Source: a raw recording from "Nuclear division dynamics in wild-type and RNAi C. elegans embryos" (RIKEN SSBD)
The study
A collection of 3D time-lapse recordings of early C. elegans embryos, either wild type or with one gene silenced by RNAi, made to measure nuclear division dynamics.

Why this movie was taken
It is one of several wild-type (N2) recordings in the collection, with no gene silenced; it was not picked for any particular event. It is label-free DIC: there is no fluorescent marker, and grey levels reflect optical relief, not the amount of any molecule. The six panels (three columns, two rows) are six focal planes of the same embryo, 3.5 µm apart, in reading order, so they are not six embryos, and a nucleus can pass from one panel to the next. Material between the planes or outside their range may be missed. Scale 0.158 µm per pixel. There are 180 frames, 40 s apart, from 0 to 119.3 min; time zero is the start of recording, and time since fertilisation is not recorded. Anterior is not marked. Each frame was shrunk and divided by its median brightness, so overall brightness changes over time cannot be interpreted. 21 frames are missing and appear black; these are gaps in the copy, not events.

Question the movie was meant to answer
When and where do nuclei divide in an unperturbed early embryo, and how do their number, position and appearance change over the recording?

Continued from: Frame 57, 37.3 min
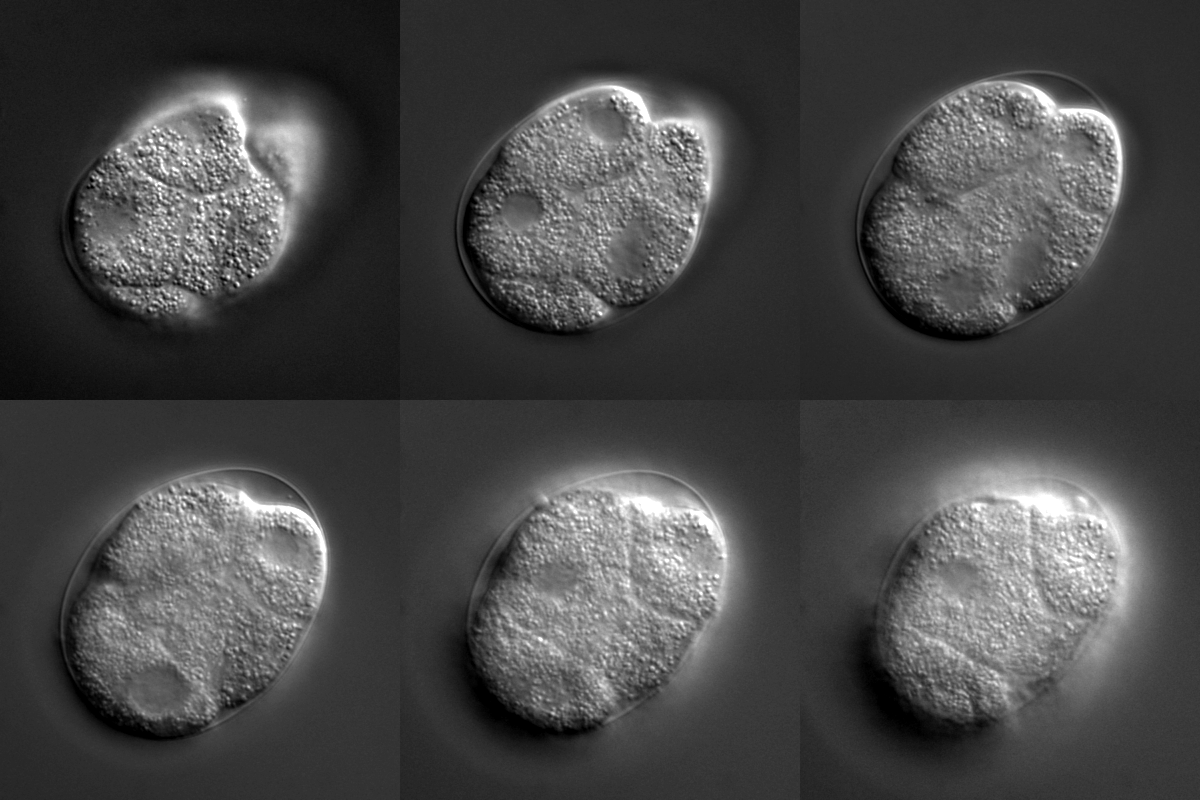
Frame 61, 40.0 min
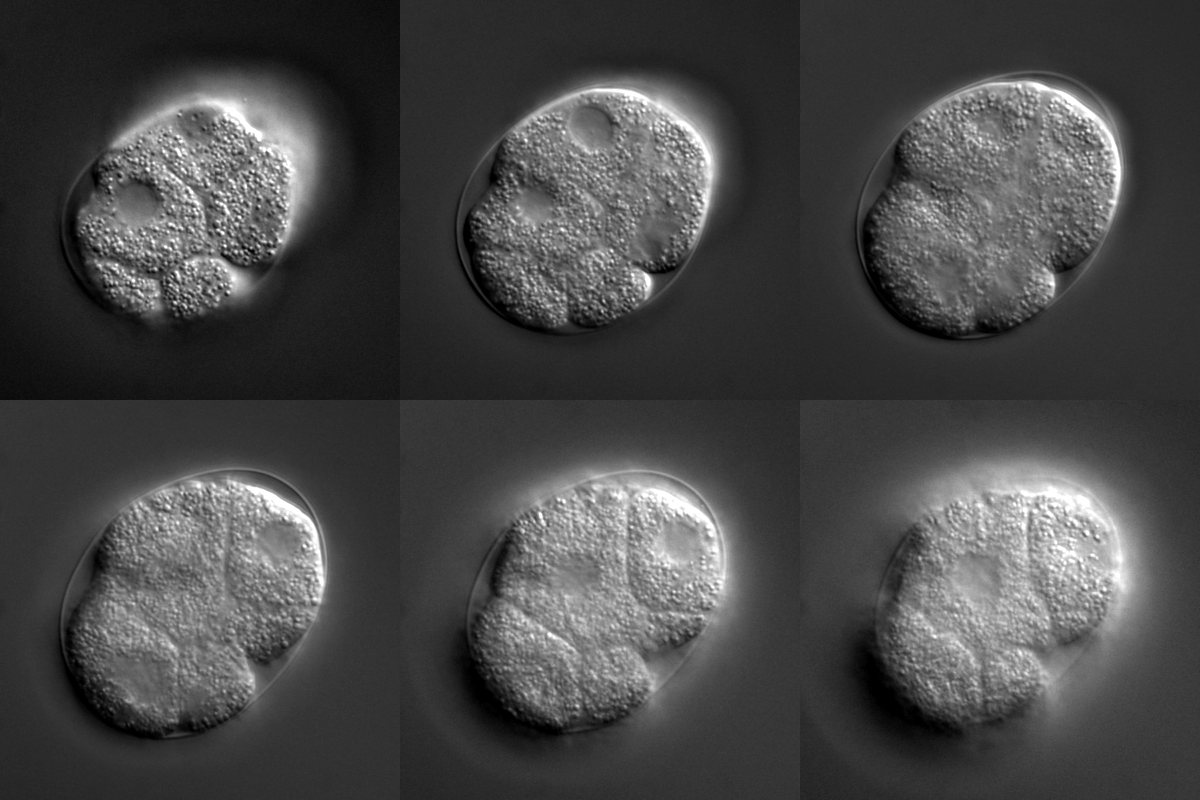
EMS is dividing along the long axis into an anterior MS and a posterior E, taking the embryo toward seven cells. Its clear zone was still elongated at 38.0 min; a furrow cut in from the ventral flank by 39.3 min and deepened by 40.0 min, rounding off a small cell beside P2. The cut resolves the spindle alignment left open earlier: it ran roughly anterior–posterior. In other work, Wnt and Src signals from P2 orient this spindle and direct E, the daughter touching P2, to form the gut. A boundary is clear in the outer planes but less so in the middle ones, so closure may be unfinished.

P2 remains undivided, but its nucleus is now less sharply outlined in the fourth plane, perhaps entering mitosis.

The AB granddaughters are in interphase, with growing nuclei; the presumed ABpr nucleus is now sharp in the first plane. The cleft between ABa's daughters has flattened, as the earlier AB cleft did, probably by adhesion and cortical relaxation.

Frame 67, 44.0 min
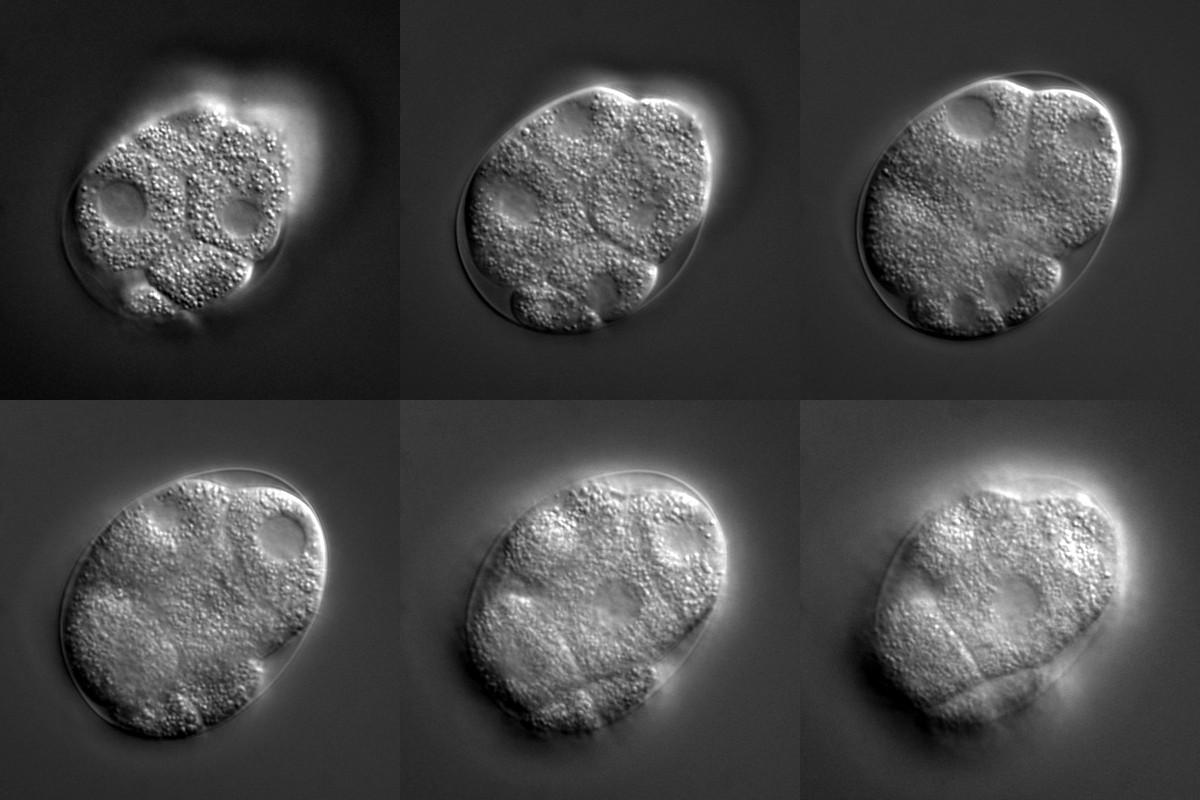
P2 has probably divided, the last of this round, bringing the embryo to about eight cells. Its posterior end retreats from the first plane at about 42.0 min, and by 42.7 min a small rounded cell stands apart beside E in the second plane. This is probably P3, with C the larger remainder in the deeper planes. C's nucleus is not resolved, so I cannot confirm that P2's cytokinesis is complete. In other work P2 reverses its polarity, placing the germline daughter next to E, which fits.

EMS's division is finished. MS's nucleus re-forms and enlarges, becoming sharp in the first plane from 42.7 min, and E has a smooth nuclear area in the second and third planes. MS lies toward the presumed right side while ABpl moves anteriorly and ventrally across the other, supporting the left–right assignment.

The AB granddaughters remain in interphase. ABal and ABar both now show nuclei in the third plane, and a notch reopens between them, suggesting cells rearranging within the shell rather than a new division.

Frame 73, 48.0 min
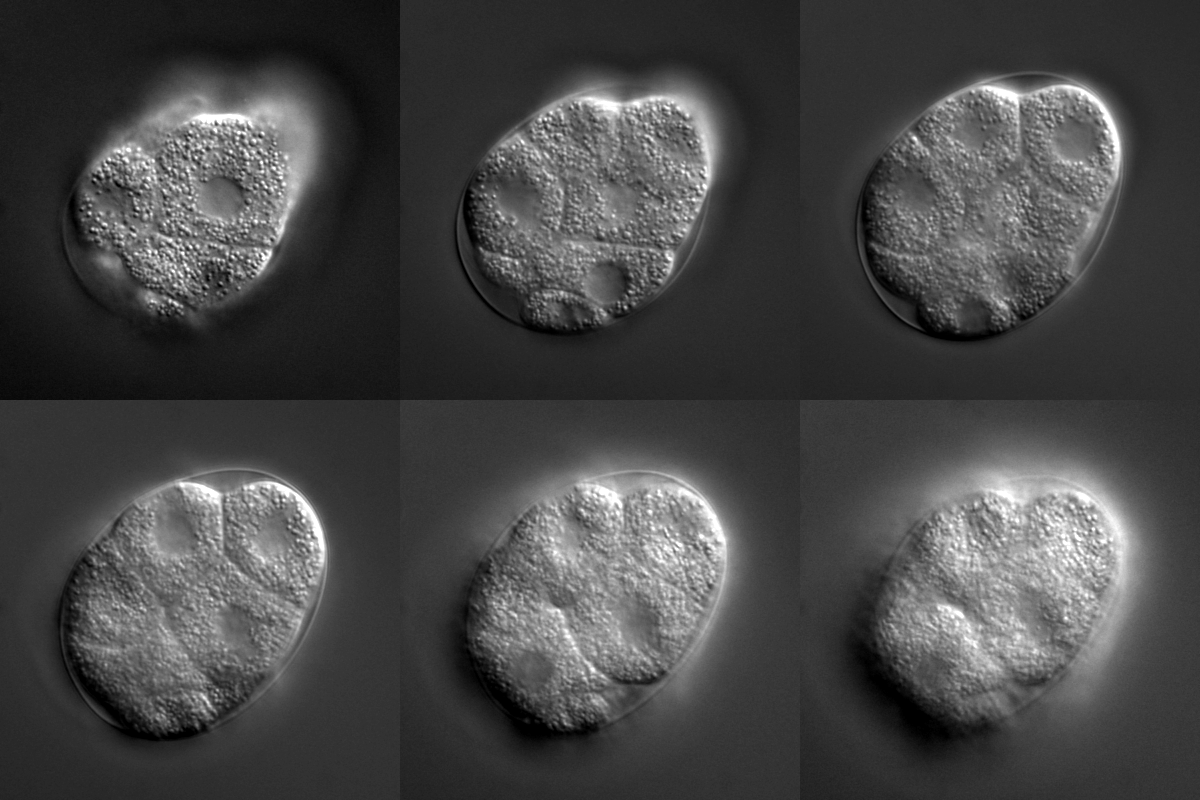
P2's division is now confirmed, giving an eight-cell embryo, and the four AB cells are probably entering mitosis together. Their nuclei are round and crisp until about 46.7 min. By 48.0 min the outlines of ABal, ABar, ABpl and ABpr have softened, consistent with envelope breakdown roughly 16 min after that of their parents. No furrow is visible. MS and E keep sharply bounded nuclei, so the lineage delay persists.

C's nucleus now appears in the fifth plane, inside a rounded cell, while P3 keeps a nuclear area in the third, resolving the earlier doubt about P2.

The cells also rearrange in depth. ABar's nucleus shifts deeper and ABal's shallower, bringing them almost level across a long, straight contact beneath the notch. ABpr sinks below the first plane as MS occupies more of it, while ABpl shifts further ventrally. The MS–E boundary flattens. Adhesion, cortical tension and shell confinement probably drive this repacking.

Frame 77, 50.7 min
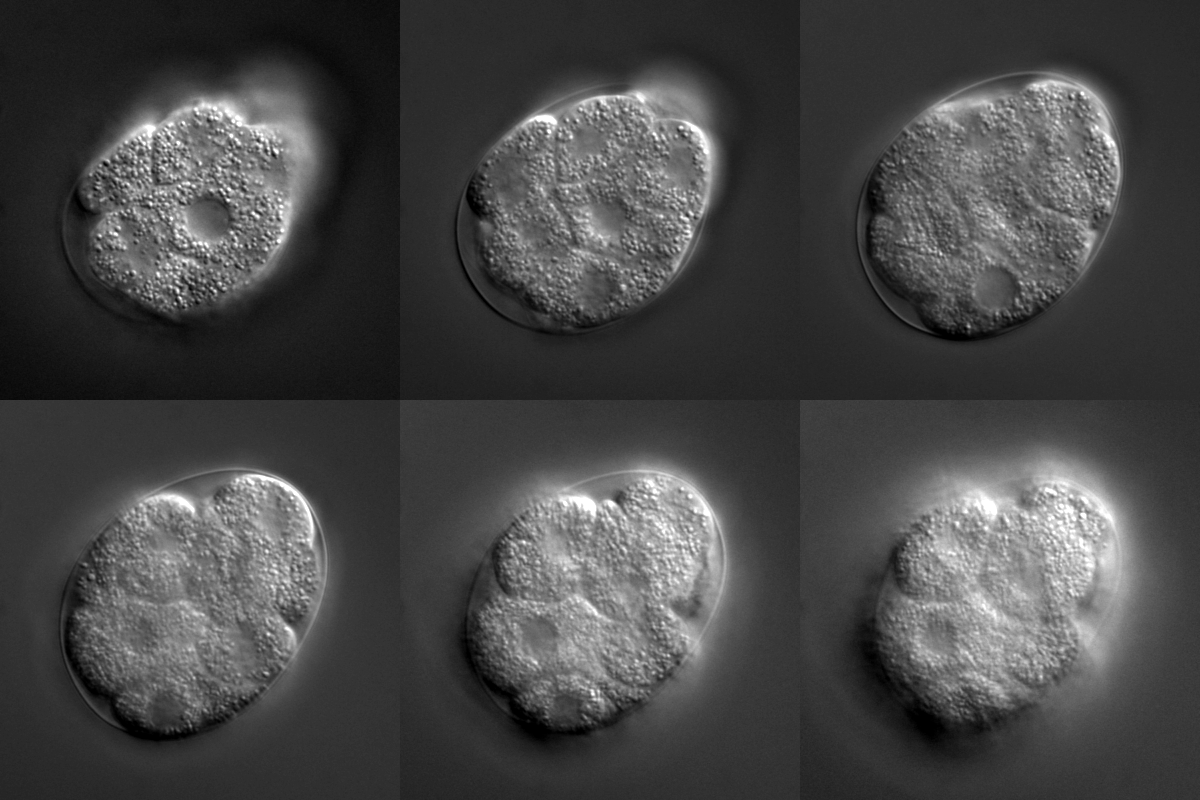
The four AB granddaughters have gone from envelope breakdown into anaphase and early cytokinesis, confirming the mitotic entry inferred at 48.0 min. ABpr shows it most clearly. By 49.3 min its nuclear area has become an elongated clear zone running roughly anterior–posterior, then it resolves into separated zones, and by 50.7 min a furrow indents the dorsal flank between the future ABpra and ABprp.

ABar instead divides largely through the depth: paired clear zones appear in the second plane and in the fifth and sixth, with the deeper half rounding up against C. In other work, contact with C and Wnt signalling skew ABar's spindle relative to its AB cousins, which fits this geometry. ABal and ABpl have also lost crisp nuclei, but their furrows are hard to tell from the deepening boundary between them. The embryo is therefore moving toward twelve cells.

MS, E and C keep clear nuclei, so the AB lead persists. E's nucleus and P3 shift deeper as ABpr's posterior half spreads into the first plane. Its elongation probably displaces them, although a slight roll of the embryo could contribute.

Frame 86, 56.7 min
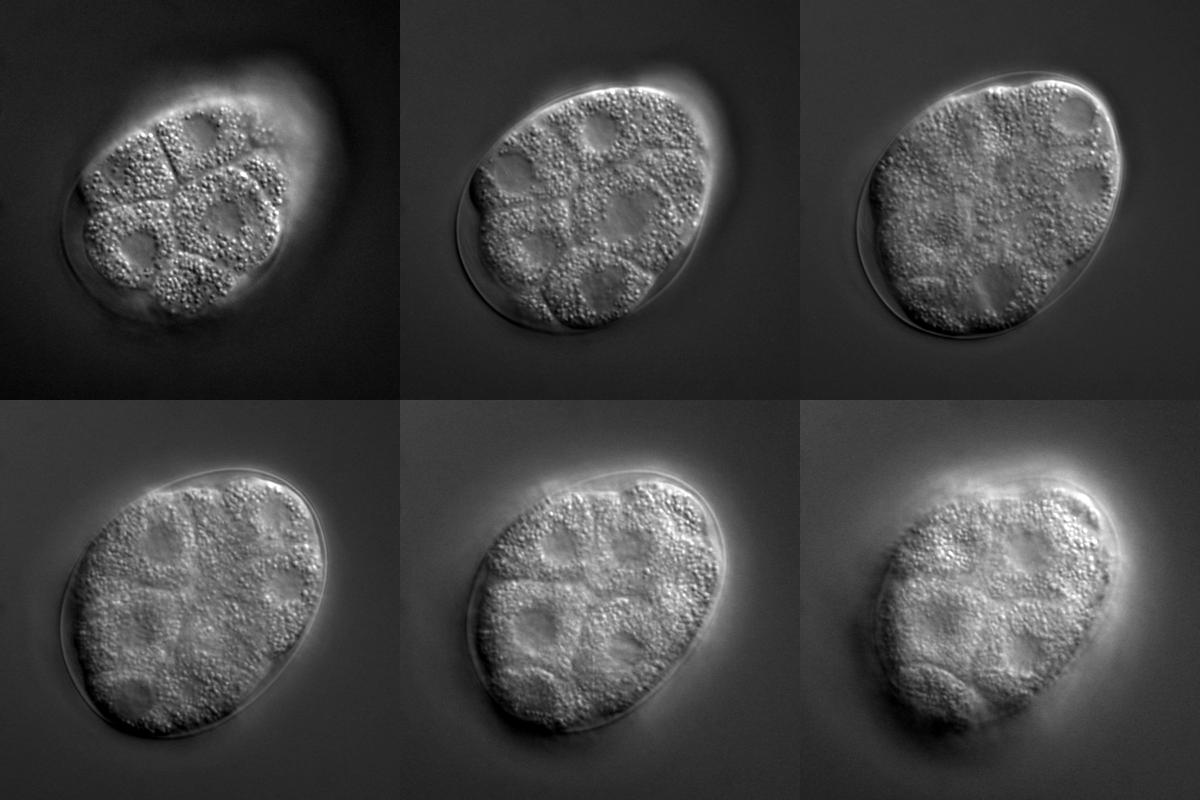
The four AB granddaughters have finished cytokinesis, giving a twelve-cell embryo: eight AB cells plus MS, E, C and P3. By 52.7 min new boundaries separate several sister pairs and small nuclei are re-forming. By 56.0 min all eight AB nuclei can be traced through the planes and have enlarged, as expected from interphase nuclear import. ABar's pair lies in the second and the fourth to fifth planes, confirming its division through the depth. ABpl's daughters, unresolved earlier, have nuclei mainly in the fifth and sixth planes; ABal's pair lies toward the anterior-ventral side. The anterior notch and the ABpra–ABprp cleft flatten as cells relax and adhere.

MS is probably now at envelope breakdown: its nucleus, crisp at 52.7 min, has become a broad, blurred clear area by 56.7 min, without a furrow. E's nucleus also softens as the cell rounds and shifts back toward the first plane, suggesting it follows closely. C's nucleus is large but still evident, and P3 stays undivided, preserving the lineage delay.

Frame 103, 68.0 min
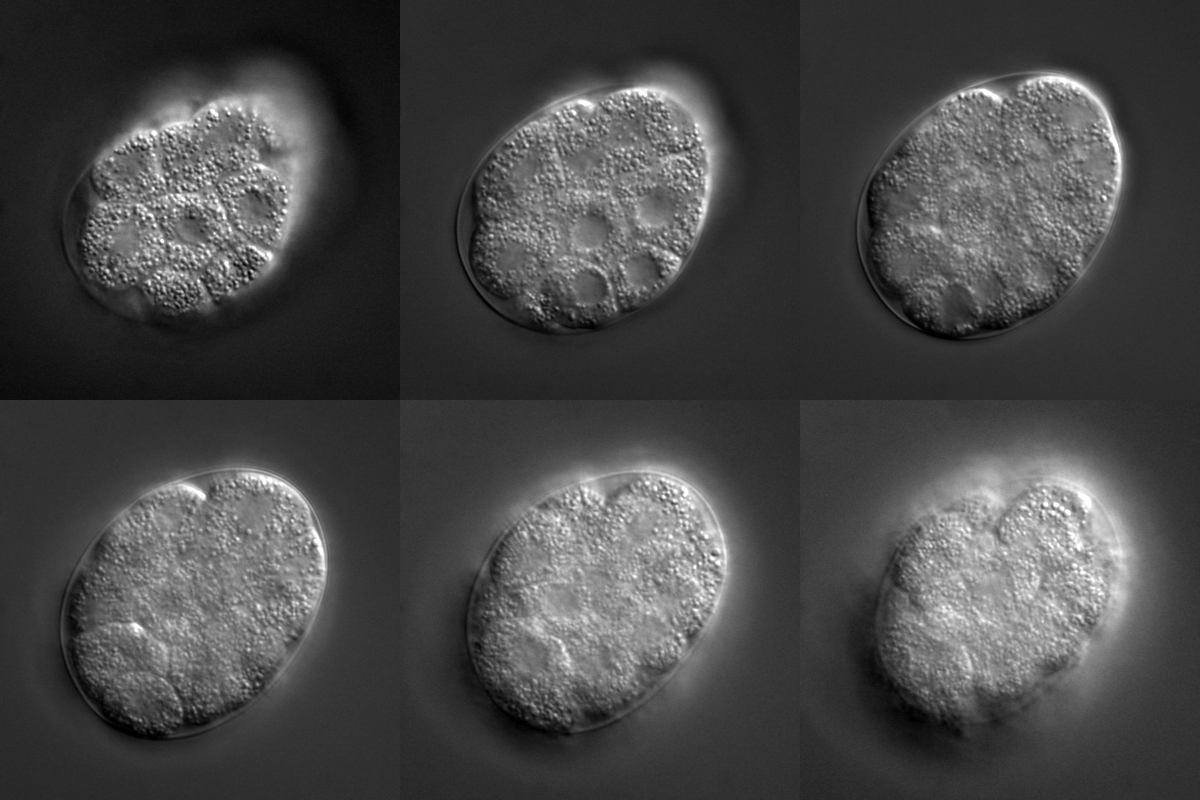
MS, E and C have divided, and the eight AB cells have since entered mitosis, taking the embryo from twelve toward about 24 cells. At 59.3 min MS holds two separated clear zones and a cleft rounds off the ventral part of E, and by 60.6 min MSa, MSp and a small rounded Ea beside Ep are distinct, confirming the mitotic entry suspected at 56.7 min. C follows: its large nucleus softens from 60.6 min and gives way to an elongated clear zone by 62.6 min, a rounded daughter bulges at the posterior-dorsal side by 64.0 min, and two nuclei have re-formed in the fifth plane by 66.7 min. P3 keeps its nucleus through 66.7 min and is rounding up by 68.0 min, with its outline softening, so it is probably entering mitosis just behind the AB cells.

The AB nuclei are mostly crisp at 64.0 min, several soften from about 65 to 66.7 min, and by 68.0 min most have blurred or vanished and the anterior-dorsal cleft has deepened. This suggests late mitosis, with some cells perhaps furrowing.

The MS and E daughters instead keep crisp nuclei in the second plane, so they are out of phase with AB. In other work, E's daughters are the first cells with a detectable G2 phase, which lengthens their cycle (PMC9641140); no ingression is evident yet.

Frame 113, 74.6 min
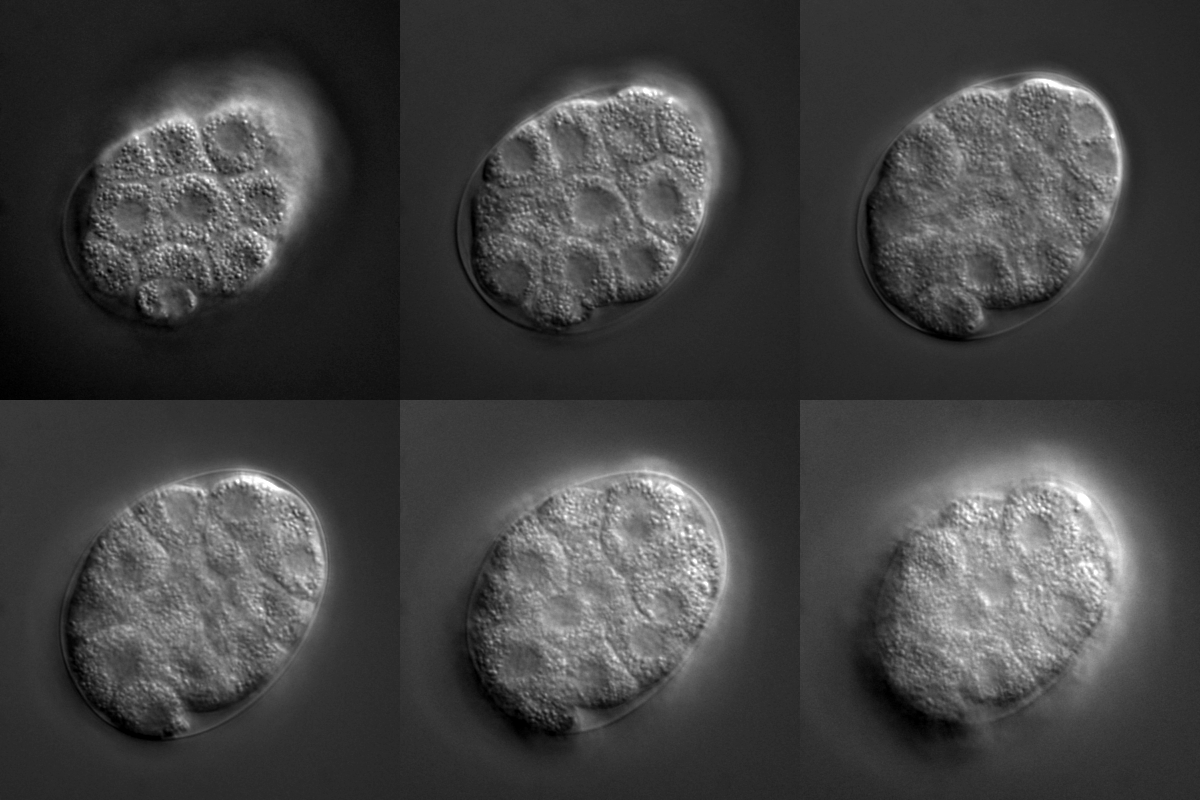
The eight AB cells have finished dividing into about sixteen and have re-entered interphase. By 69.3 min new boundaries split the broad AB cells in the first plane, and small nuclei are returning. These enlarge and sharpen through 74.6 min, which fits envelope reassembly and nuclear import. This confirms the late mitosis inferred at 68.0 min. The deep anterior-dorsal cleft flattens mostly by 70 min, again as rounded cells relax and adhere.

The MS and E daughters keep large, smooth nuclei throughout, so their longer cycles are still running. The posterior-most E nucleus shifts inward as its neighbours change; this could be repacking, and ingression is not established.

P3 has divided as well. It was rounded with a blurred nucleus at 68–68.6 min; from about 70.6 min a small cell pushes out at the posterior-ventral end, and two separate nuclear areas persist there, one in the first plane and one in the fourth, roughly 10 µm apart in depth. These are presumably D and P4, though DIC does not show which is the germline cell. That completes the round at about 24 cells: sixteen AB, two each from MS, E and C, plus D and P4.

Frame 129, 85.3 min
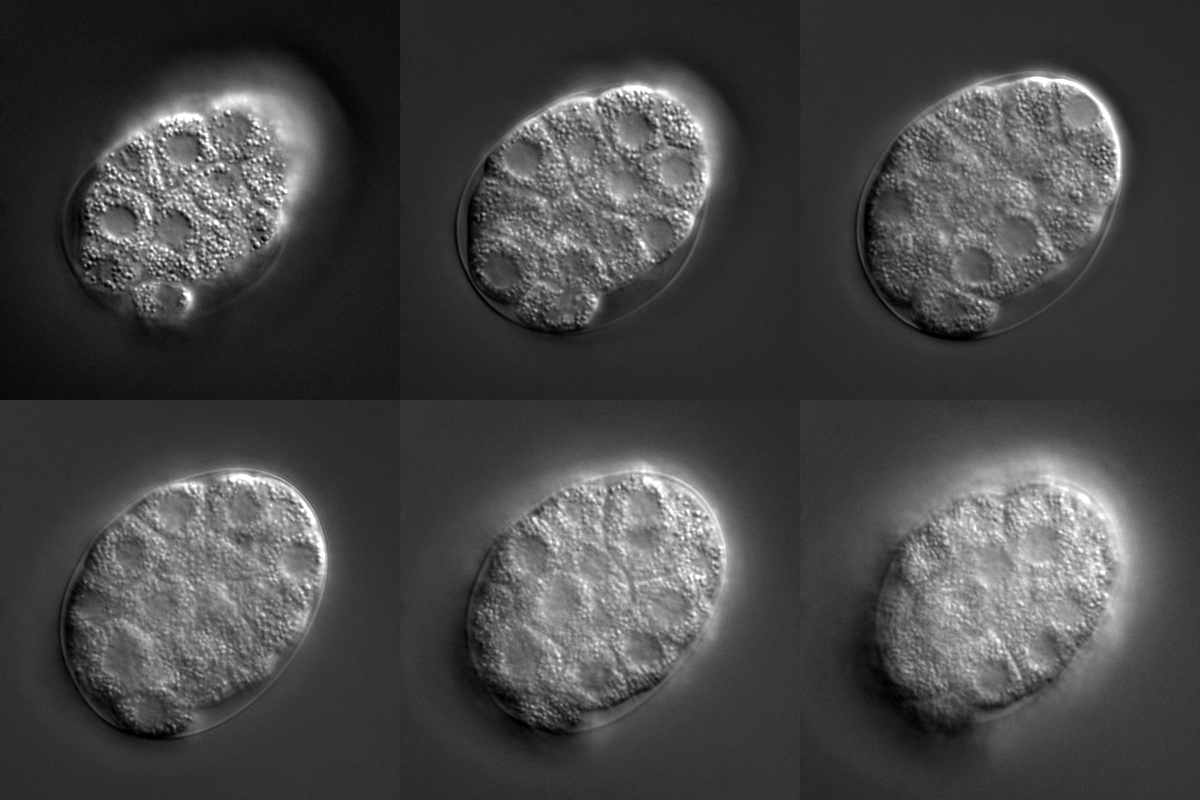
The MS daughters have divided, taking the embryo to about 26 cells, while the E pair stays in interphase and may be starting gastrulation. The two large MS nuclei in the second plane are still present at 78.0 min but gone by 80.0 min, marking envelope breakdown. A ventral cleft and new boundaries appear by 82.0 min, and small nuclei return by 83.3–85.3 min. The AB cells largely keep smooth nuclei, so their next round has not begun.

The Ea and Ep nuclei now lie side by side mainly in the third plane, deeper than before. The ventral surface flattens away from the eggshell, and a probable MS daughter occupies Ea's former position. In other work, apical myosin constriction draws E cells inward as MS neighbours cover them. That fits, but displacement by the MS divisions could contribute, and closure is not established.

Separate nuclei in the first and fourth planes of the posterior-ventral protrusion support P3's division into D and P4.

